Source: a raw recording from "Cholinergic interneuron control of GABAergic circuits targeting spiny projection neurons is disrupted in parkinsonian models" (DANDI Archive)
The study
Cholinergic interneurons release acetylcholine in the striatum, where it acts on GABAergic interneurons that regulate spiny projection neurons. The authors compare this circuit in control mice and Parkinson's disease models.

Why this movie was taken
It is one of many repeated trials imaging electrically evoked acetylcholine release in control and model mice; it was not picked for what it shows. It comes from a model mouse (male C57BL/6; keywords mention dopamine depletion): mouse 2, slice 3, field 2, trial 3. A live 280 µm sagittal striatal slice is imaged by two-photon microscopy (920 nm). GRAB-ACh3.0 is a membrane sensor that brightens when it binds extracellular acetylcholine. Left: fluorescence, fixed contrast. Right: dF/F against the 3 s before the pulse, -20% (black) to +150% (white). The scanned disc is 50 µm across; black corners and central dot are unscanned. The clip runs 0 to 10.07 s, 197 frames, about 51 ms apart. One electrical pulse is logged at 4.95 s, from a bipolar electrode outside the field. Frames have 3-frame temporal and spatial smoothing, so brief or fine changes are blurred; flicker is photon noise. Motion and bleaching are uncorrected. Any drug in the bath is not specified.

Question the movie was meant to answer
Does the acetylcholine signal change around a single pulse in this field, and if so when, where, by how much and for how long?

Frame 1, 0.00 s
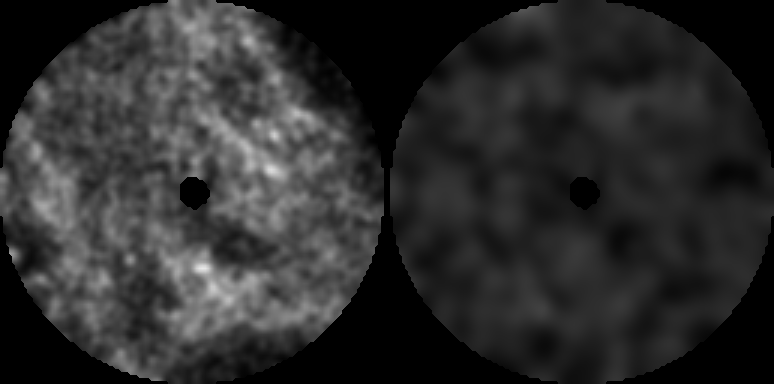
The tissue is striatal neuropil, a dense felt of axons, dendrites and glial processes in which sparse cholinergic interneurons, only a percent or two of striatal neurons, supply most of the acetylcholine through very branched axons. GRAB-ACh3.0 sits in the membranes of expressing cells and brightens as acetylcholine binds, so it reports transmitter outside the cells, not the firing of any one neuron. Its uneven resting glow traces where sensor-bearing membrane lies: brighter streaks are probably bundled or larger processes, and the dim hollows are probably unlabelled cell bodies, fibre bundles or vessels.

In other striatal slices, these interneurons often fire spontaneously, acetylcholinesterase clears what they release within a fraction of a second, and muscarinic autoreceptors restrain further release. Acetylcholine also excites some GABAergic interneurons through nicotinic receptors, which in turn inhibit spiny projection neurons. Dopamine normally restrains the cholinergic cells through D2 receptors, a brake that dopamine loss would weaken. The coming pulse tests how much acetylcholine the axons here can release, and how fast it is cleared.

For now the field is at rest: dF/F stays near zero throughout, with only faint, noise-like mottling and no local release site. Steady tonic acetylcholine could still be present, because it would be hidden in the baseline.

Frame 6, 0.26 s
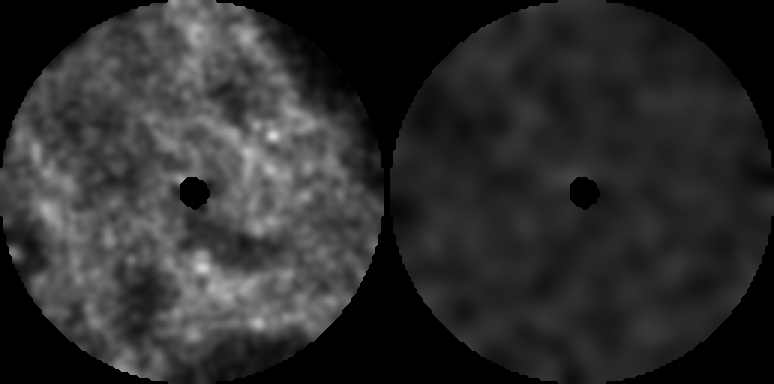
Extracellular acetylcholine stays level across this quarter second, with no detectable release event. The faint dF/F patches rearrange from one frame to the next without any of them growing, spreading or fading in place, as acetylcholine leaving an axon and then being broken down should do, so photon noise is the likelier explanation.

If cholinergic axons here are firing spontaneously, their output is probably too small, too scattered or too steady to stand out. A synchronous burst strong enough to raise acetylcholine across the neuropil should have lifted the whole field, and none did. Because dF/F is referenced to the 3 s just before the pulse, a value near zero this early also suggests that sensor brightness and tonic acetylcholine are already close to their pre-pulse level.

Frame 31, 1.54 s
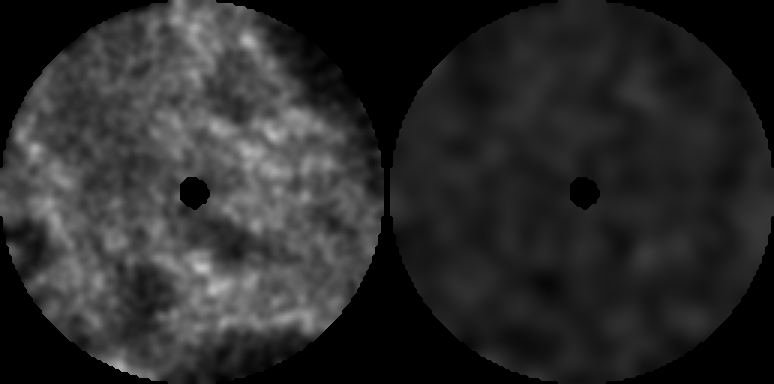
Extracellular acetylcholine still shows no detectable release over this further 1.3 s. The dF/F mottling never settles into a site that rises and decays, and the sensor-poor hollows keep their places, so tissue movement is not masking a response. The field mean slides by only a point or two, from about +3 to about +1%, a slow shared drift that slight bleaching explains more simply than a falling acetylcholine tone.

The longer wait makes the silence a little more informative. In other slices, cholinergic interneurons commonly fire a few times per second, so a spontaneously active cell with axon here would probably have fired more than once by now. Unsynchronised spikes from a few axons may release too little at any one place to rise above photon noise, or blend into a steady tone already counted in the baseline; quiet axons would look the same. Weakened D2 restraint after dopamine loss could raise that tone, but a relative signal from one field cannot show it.

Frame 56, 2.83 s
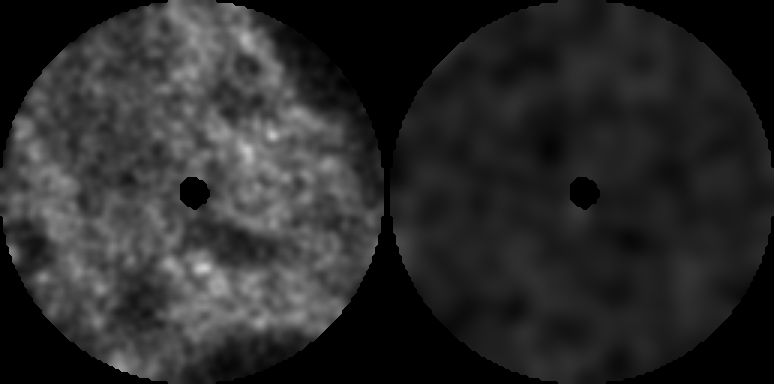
Acetylcholine outside the cells shows no detectable release over these 1.3 s. The small bright and dark dF/F patches, including a dark one near the centre at the end, do not last from one sampled moment to the next. GRAB-ACh3.0 dims more slowly than a frame lasts once acetylcholine is gone, so a sizeable release should have left a patch that persisted and then faded in place.

From about 1.95 s the tissue is inside the window that defines zero, so a mean near zero is now partly built in. The more useful evidence is that the field shows no step as it enters that window, only a slow decline of a point or so that has run since the start. Slight bleaching is the likeliest cause, although a gentle fall in tonic acetylcholine would look the same. Tonic release and its breakdown by acetylcholinesterase are therefore probably close to balance, but that balance cannot reveal how high the tone is, or whether dopamine loss has raised it.

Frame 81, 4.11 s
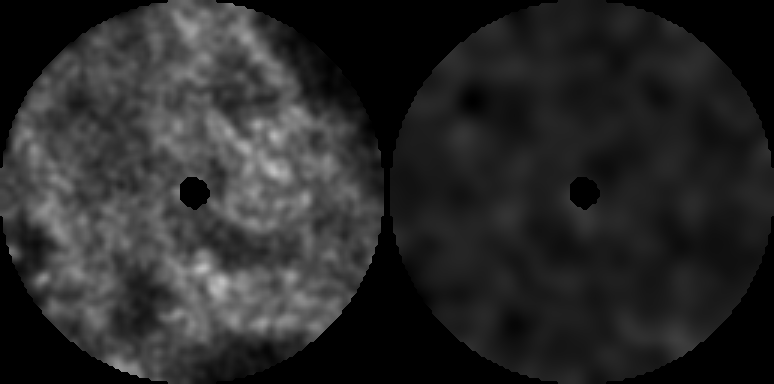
Extracellular acetylcholine remains at its resting level, with no visible release over these 1.3 s, up to about 0.8 s before the pulse. Patches of dF/F still come and go between sampled moments; the darkest one at the end has no counterpart a fifth of a second earlier, so it is more likely photon noise than a local fall in acetylcholine.

This whole interval lies inside the zero-defining window, so the fluorescence itself is the better witness: the sensor-bearing neuropil keeps its overall brightness and the hollows keep their places, arguing against a slow rise in tone, marked bleaching or tissue drift.

No large spontaneous burst has occurred here that would leave vesicles depleted or muscarinic autoreceptors strongly engaged just before the pulse. The axons are therefore probably near their usual resting readiness, though steady autoreceptor restraint from tonic acetylcholine would be invisible.

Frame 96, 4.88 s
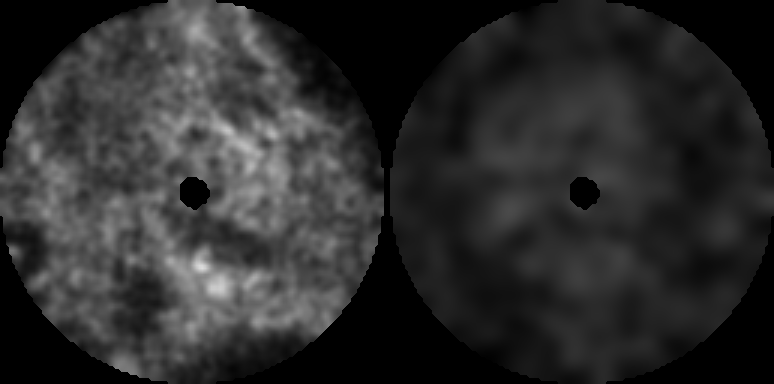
Acetylcholine release is probably just beginning to register. Through 4.73 s the neuropil stays at rest, but at 4.88 s dF/F rises to roughly +10 to +20% across a broad central area, while much of the rim stays near baseline. Unlike the earlier mottling, this rise is coherent over tens of micrometres, too broad for a single release site.

It appears about 70 ms before the logged pulse, but the three-frame smoothing can pull in signal from the next frame, whose scan spans the pulse. Spontaneous release is possible, though an evoked response is likelier. The central shape is not yet evidence of a central source: if the disc is scanned in a spiral from rim to centre, only the central part was sampled after the pulse.

Underneath, the pulse probably drives many cholinergic axons to release together, faster than acetylcholinesterase can clear the transmitter. The following frames must show whether the rim joins in.

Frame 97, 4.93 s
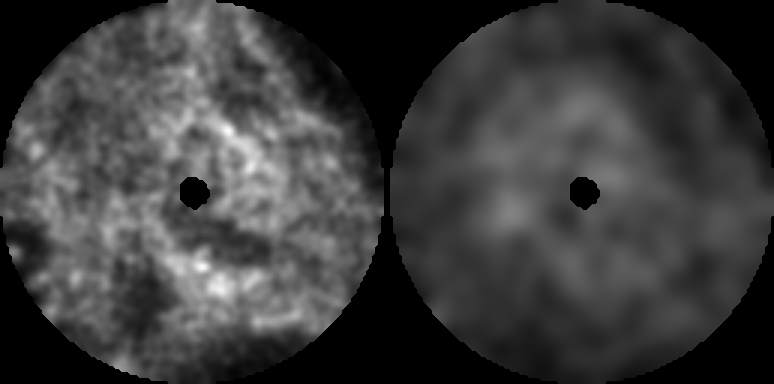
Acetylcholine is now building up outside the cells across most of the field, as a synchronous volley of release should make it do. In 50 ms, dF/F over the central neuropil roughly triples to about +30 to +45%, and much of the rim begins to join in at perhaps +10 to +20%, while the upper right edge stays near zero. The rise outlines no single axon, so many release sites probably contribute, with diffusion and the smoothing blending them.

The brightest patch, left of centre, was already among the brightest a frame ago and has grown in place to about +60%, unlike the earlier noise. Its resting glow is close to the field average, so a dim baseline does not account for it; denser release or locally more responsive membrane could.

The growth across the logged pulse favours evoked over spontaneous release. The weaker rim still fits rim-to-centre scanning, because temporal averaging mixes in more pre-pulse signal there, so neither spread from the centre nor the true size of the rise can be read yet.

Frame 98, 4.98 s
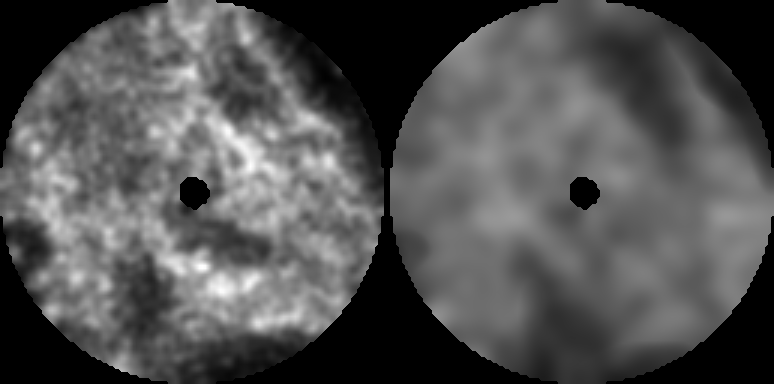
Acetylcholine is now elevated through nearly all of the neuropil, about 30 ms after the logged pulse. Most of the field reaches roughly +40 to +65% dF/F, and the sensor-bearing membranes are visibly brighter too. The rim gains most and nearly catches up with the centre, weakening the idea of a central source and supporting the scan-order explanation for the earlier gradient. Such a rapid, widespread rise fits many cholinergic axons releasing almost together, outpacing acetylcholinesterase. The pulse may drive them directly or through synaptic inputs; this frame cannot separate the two.

Two bands lag at about +10 to +25%, one up and right of the centre, one below and slightly left of it. They overlap sensor-poor hollows only in part: both also cover membrane with an ordinary or bright resting glow. Sensor held inside a cell body, out of reach of extracellular acetylcholine, or locally weaker release could explain that better than a lack of sensor.

The left-central patch grows to nearly +80%, still well above its surroundings, so it remains a candidate for denser release. Smoothing still blurs the onset, and the peak is not yet established.

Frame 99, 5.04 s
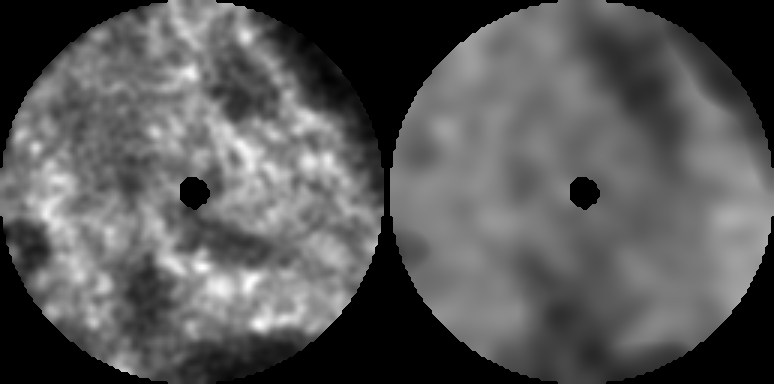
Acetylcholine release has probably almost finished, and the sensor is near its peak about 90 ms after the pulse. Around the centre dF/F has levelled off at roughly +50%, slightly below the last frame, while the outer neuropil still climbs, to about +55 to +65% on the left and +70 to +85% along the right edge. That late rim gain need not be outward spread: with rim-to-centre scanning, the last pre-pulse sample would leave the rim's three-frame average only now.

A fast rise that flattens suits one brief, synchronous volley better than prolonged release. In other preparations acetylcholinesterase removes the transmitter quickly, and GRAB-ACh3.0 follows with some lag, so the plateau may already outlast the free acetylcholine.

Much of the rim now exceeds the centre, further weakening the idea of a central source. Along the right edge the resting glow is near average and the absolute brightening is also larger than elsewhere, so denser release or more responsive membrane is likelier there than a dim baseline. The two weak bands persist in place, at about +20%, which suggests a lasting property of that tissue.

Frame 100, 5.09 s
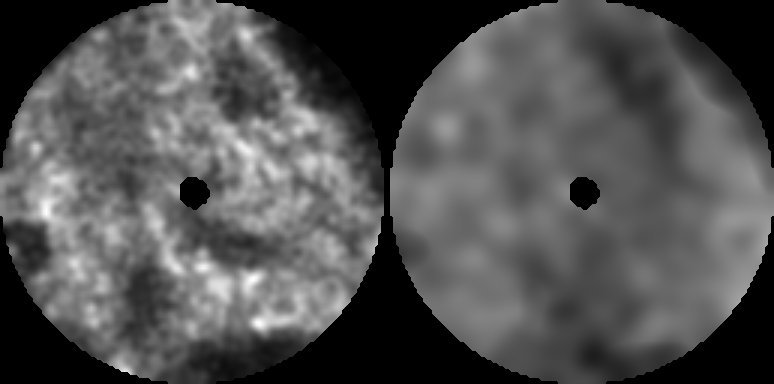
Acetylcholine clearance now outweighs any remaining release, and the sensor has begun to dim about 140 ms after the pulse. Across the central neuropil dF/F falls from roughly +50 to +60% to +40 to +50%, and the outer neuropil slips to about +55 to +65%, with the sensor-bearing membranes dimming too. The peak therefore lay around 4.98 to 5.04 s, within the blur of the smoothing.

The fall is shared by most of the field and happens in place, without a front moving outward, so local breakdown by acetylcholinesterase probably matters more than diffusion out of the field. Bleaching is unlikely to take away this much in 50 ms after a stable baseline. Because GRAB-ACh3.0 releases its ligand slowly, free acetylcholine has probably fallen further than the signal shows.

This early turnover argues against prolonged release, although a weak tail of it, or autoreceptor restraint of it, would not be visible here.

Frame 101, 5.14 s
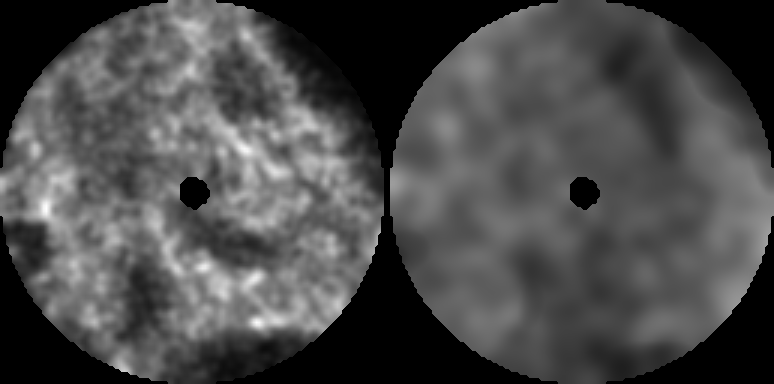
Acetylcholine clearance continues to outpace release, and the sensor keeps dimming about 190 ms after the pulse. Central neuropil falls from roughly +40 to +50% to +30 to +40% dF/F, and the outer neuropil slips to about +35 to +55%, with the right and left edges still highest. This second consecutive fall makes a lasting plateau less likely.

The drop is again shared and in place, as expected if acetylcholinesterase works throughout the neuropil. Its pace, seven to eight points per frame, probably reflects acetylcholine leaving GRAB-ACh3.0 as well as enzymatic breakdown. Nicotinic receptors on GABAergic interneurons may therefore have met a briefer pulse than the sensor shows.

Small patches toward the upper left stay some 25 to 30 points brighter than the field average while dimming with it. One was already brighter at 4.98 s, far enough back to share no averaged frames with this one, so it is unlikely to be noise alone. Denser release or more responsive membrane could explain it.

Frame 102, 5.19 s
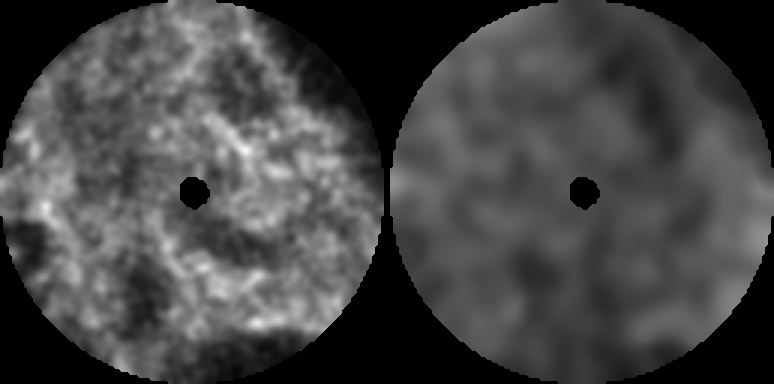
Acetylcholine is still being cleared, and the sensor dims by a similar fraction each frame, about 240 ms after the pulse. Central neuropil slips from roughly +30 to +40% dF/F to +25 to +35%, and most outer neuropil to about +25 to +45%. The field loses six to seven points, slightly less than the seven to eight of each previous step, and about 17 to 18% of what remained each time. Such a proportional fall is what acetylcholine leaving GRAB-ACh3.0, first-order breakdown by acetylcholinesterase, or both would give; it does not require a tail of release.

The upper-left patches blend more into their surroundings but still lie above the field average. The same places also tended to be bright at frames too far apart to share averaged data, so they are more likely real local differences in release or sensor responsiveness than carried-over noise. The left and right edges remain highest. No second rise appears, so a strong renewed volley, such as rebound firing of the cholinergic cells, is not evident so far.

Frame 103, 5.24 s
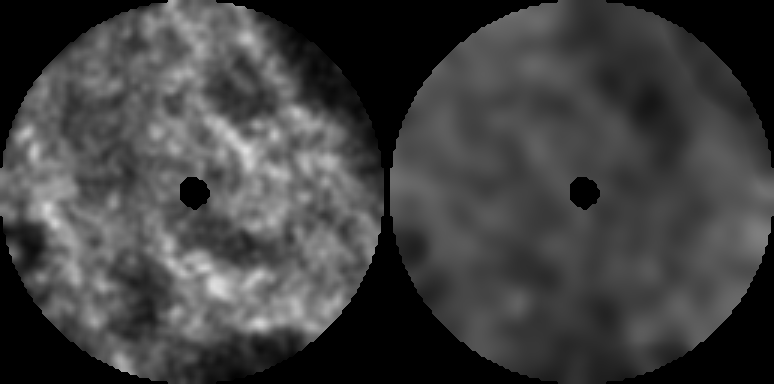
Acetylcholine bound to the sensor keeps falling about 290 ms after the pulse. Central neuropil eases from roughly +25 to +35% dF/F to about +20 to +30%, and most outer neuropil to +20 to +40%, a loss of about five points. Averaged over the field, the signal has now lost half its peak in roughly 200 ms; the centre, which peaked a frame earlier, has taken about 250 ms.

This step removes about the same fraction as the ones before, so the decay is slowing only as a simple exponential should. In striatal slices, blocking acetylcholinesterase lengthens the GRAB-ACh half-life after a single pulse (PMC13449880), so enzymatic breakdown probably shapes this fall together with sensor unbinding. Because the sensor lags, 200 ms is probably an upper limit on how long acetylcholine itself took to halve.

The two weak bands are at about +10%, also roughly half of their smaller peak, so they lose signal at a similar pace. No second release appears, and the field has not yet returned to rest.

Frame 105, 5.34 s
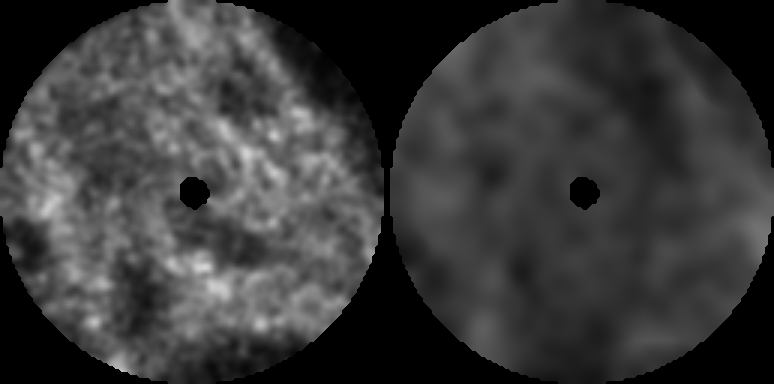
Acetylcholine continues to leave the sensor, and the neuropil is nearing rest about 390 ms after the pulse. Over 100 ms, dF/F around the centre falls from roughly +20 to +30% to about +12 to +20%, while most outer neuropil eases to about +10 to +30%. The sensor-bearing membranes dim along with it.

The field loses about four points and then about three, so the fall keeps slowing as the signal shrinks, still by roughly 16 to 17% per frame. A single exponential with a time constant near 0.3 s describes the decay since 5.09 s. A fall this proportional argues against a substantial tail of release holding it up. It fits breakdown by acetylcholinesterase and emptying of GRAB-ACh3.0, whose shares cannot be separated here.

The right edge remains highest but declines at nearly the same pace, so its difference probably lies in the starting amplitude rather than in failed clearance. No second volley appears.

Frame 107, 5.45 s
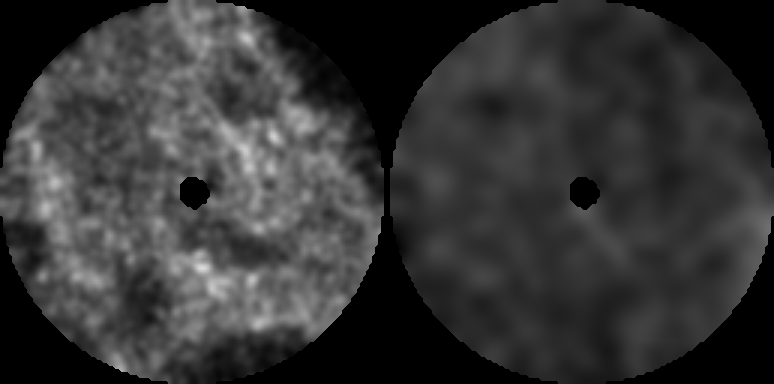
Most of the evoked acetylcholine signal has now gone, about 500 ms after the pulse, though GRAB-ACh3.0 is not quite back to rest. Over these 100 ms central neuropil eases from roughly +12 to +20% dF/F to about +8 to +20%, and most outer neuropil to +5 to +25%. The loss of two to three points per frame is smaller than before, as expected if the last occupied sensors are emptying and little free acetylcholine remains.

The left side no longer stands out from the rest, while the right edge stays highest at about +20 to +28%. Its resting glow is close to average, so a dim baseline is not a good explanation; more responsive membrane, a larger local release or slightly slower clearance remain possible.

A faint oblique streak beside the centre becomes clearer over sensor-poor tissue. It might be a fine sensor-bearing process, but averaged noise over a dim baseline is as likely, so it is not evidence of renewed release.

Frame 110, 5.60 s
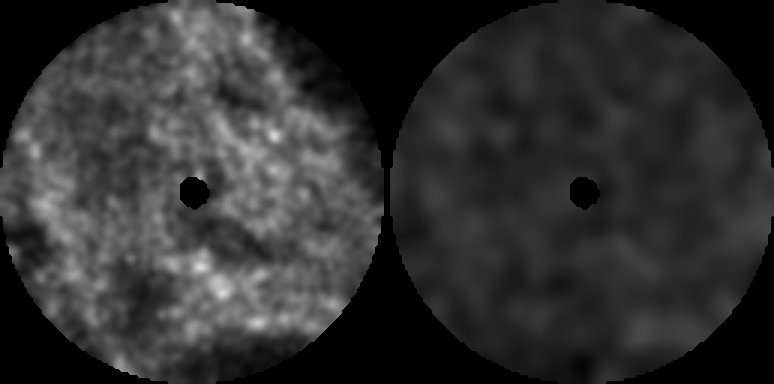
Acetylcholine has nearly returned to its resting level, about 650 ms after the pulse. Over these 150 ms the central neuropil slips from roughly +8 to +15% dF/F to about +3 to +10%, only a point or two per frame, so its mean is still probably slightly above zero while local differences are no larger than flicker. The right edge has eased to perhaps +12 to +18%. Because it declines with the rest, trapped acetylcholine or a lasting failure of local breakdown is unlikely.

This slow tail is probably the last GRAB-ACh3.0 emptying, although a trace of ongoing release would look similar. The oblique streak beside the centre disappears within a frame or two, so it was most likely noise.

No dip below baseline is evident. In other slices, cholinergic interneurons often pause after synchronous excitation, and autoreceptors can restrain release, but neither would be detectable until this tail has cleared, and then only if tonic acetylcholine was high enough to fall visibly.

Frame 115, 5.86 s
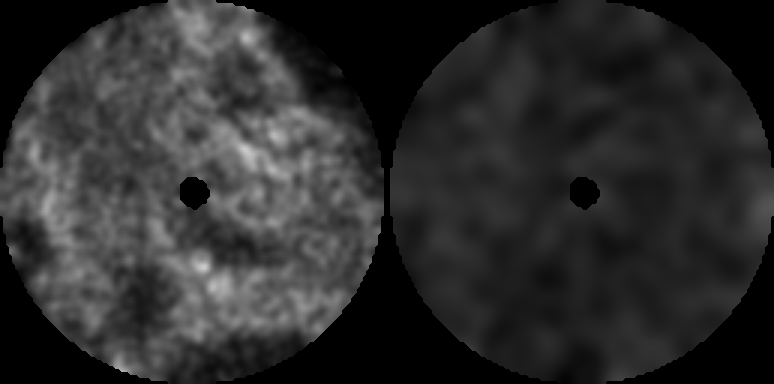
Extracellular acetylcholine is now close to its resting level about 900 ms after the pulse, though a small shared tail remains. The field mean drifts from about +8% to about +3 to +4% dF/F over 260 ms, a loss several times larger than its own flicker, while locally the bright and dark patches again rearrange as they did before stimulation. GRAB-ACh3.0 has probably almost emptied, so the visible response to this one pulse lasts about a second or slightly longer; free acetylcholine was probably raised for less time.

Only a small patch at the right edge stays clearly above its surroundings, at perhaps +10 to +15%. It had the largest response, so part of this is its own longer visible tail; slightly slower local clearance is possible, while noise also contributes at this level.

The field shows neither a second release nor a shared fall below baseline. A pause in cholinergic firing therefore remains possible but undetected: the last of the tail could mask it, or resting acetylcholine may be too low for its loss to show.

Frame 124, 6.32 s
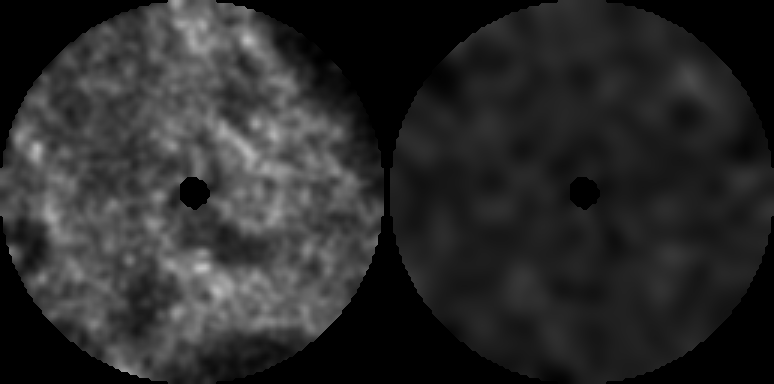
Extracellular acetylcholine has all but settled at its resting level, with no further release visible up to about 1.4 s after the pulse. Mean dF/F slips from about +3% to about +1%, and the bright and dark patches rearrange as they did before stimulation. The right edge averages six to seven points above the field through most of this interval and drops only at its end. That exceeds its pre-pulse wander, so a slightly longer local tail is possible, but the excess is small and its cause cannot be read here.

With the tail nearly gone, a fall in tonic acetylcholine should be easier to see, yet the field shows no shared dip below baseline. The dark spots toward the upper right are small and short-lived, more like noise than a local loss of transmitter. In other slices, cholinergic interneurons driven to a single spike by thalamic input pause for about 0.6 s, a response lost in parkinsonian mice made dyskinetic with L-DOPA (PMC12187130), so a pause could have ended beneath the tail or not occurred, or tonic acetylcholine could be too low to reveal it. The return to nearly the same baseline suggests that the pulse left no lasting change in tone large enough to detect.

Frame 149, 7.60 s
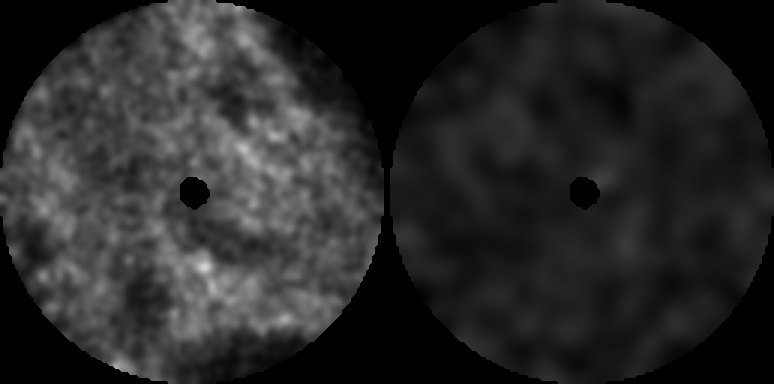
Extracellular acetylcholine stays at its resting level through about 2.65 s after the pulse, with no second release or lasting fall. Mean dF/F remains within a few points of zero, and the mottling rearranges between sampled moments, including the faint bright area left of centre at the end, which has no clear forerunner.

The evoked signal took roughly 200 ms to halve, so another field-wide volley of similar size should have left a visible remnant in at least one of these samples. Rebound firing that strong is therefore unlikely, although scattered spikes from single axons could still pass unseen.

The sensor-bearing neuropil and its hollows also keep their brightness and places, so neither marked bleaching nor drift is likely to be hiding a slow change. Release and breakdown by acetylcholinesterase have probably returned to their earlier balance; whether dopamine loss has raised that tone remains unreadable from a relative signal.

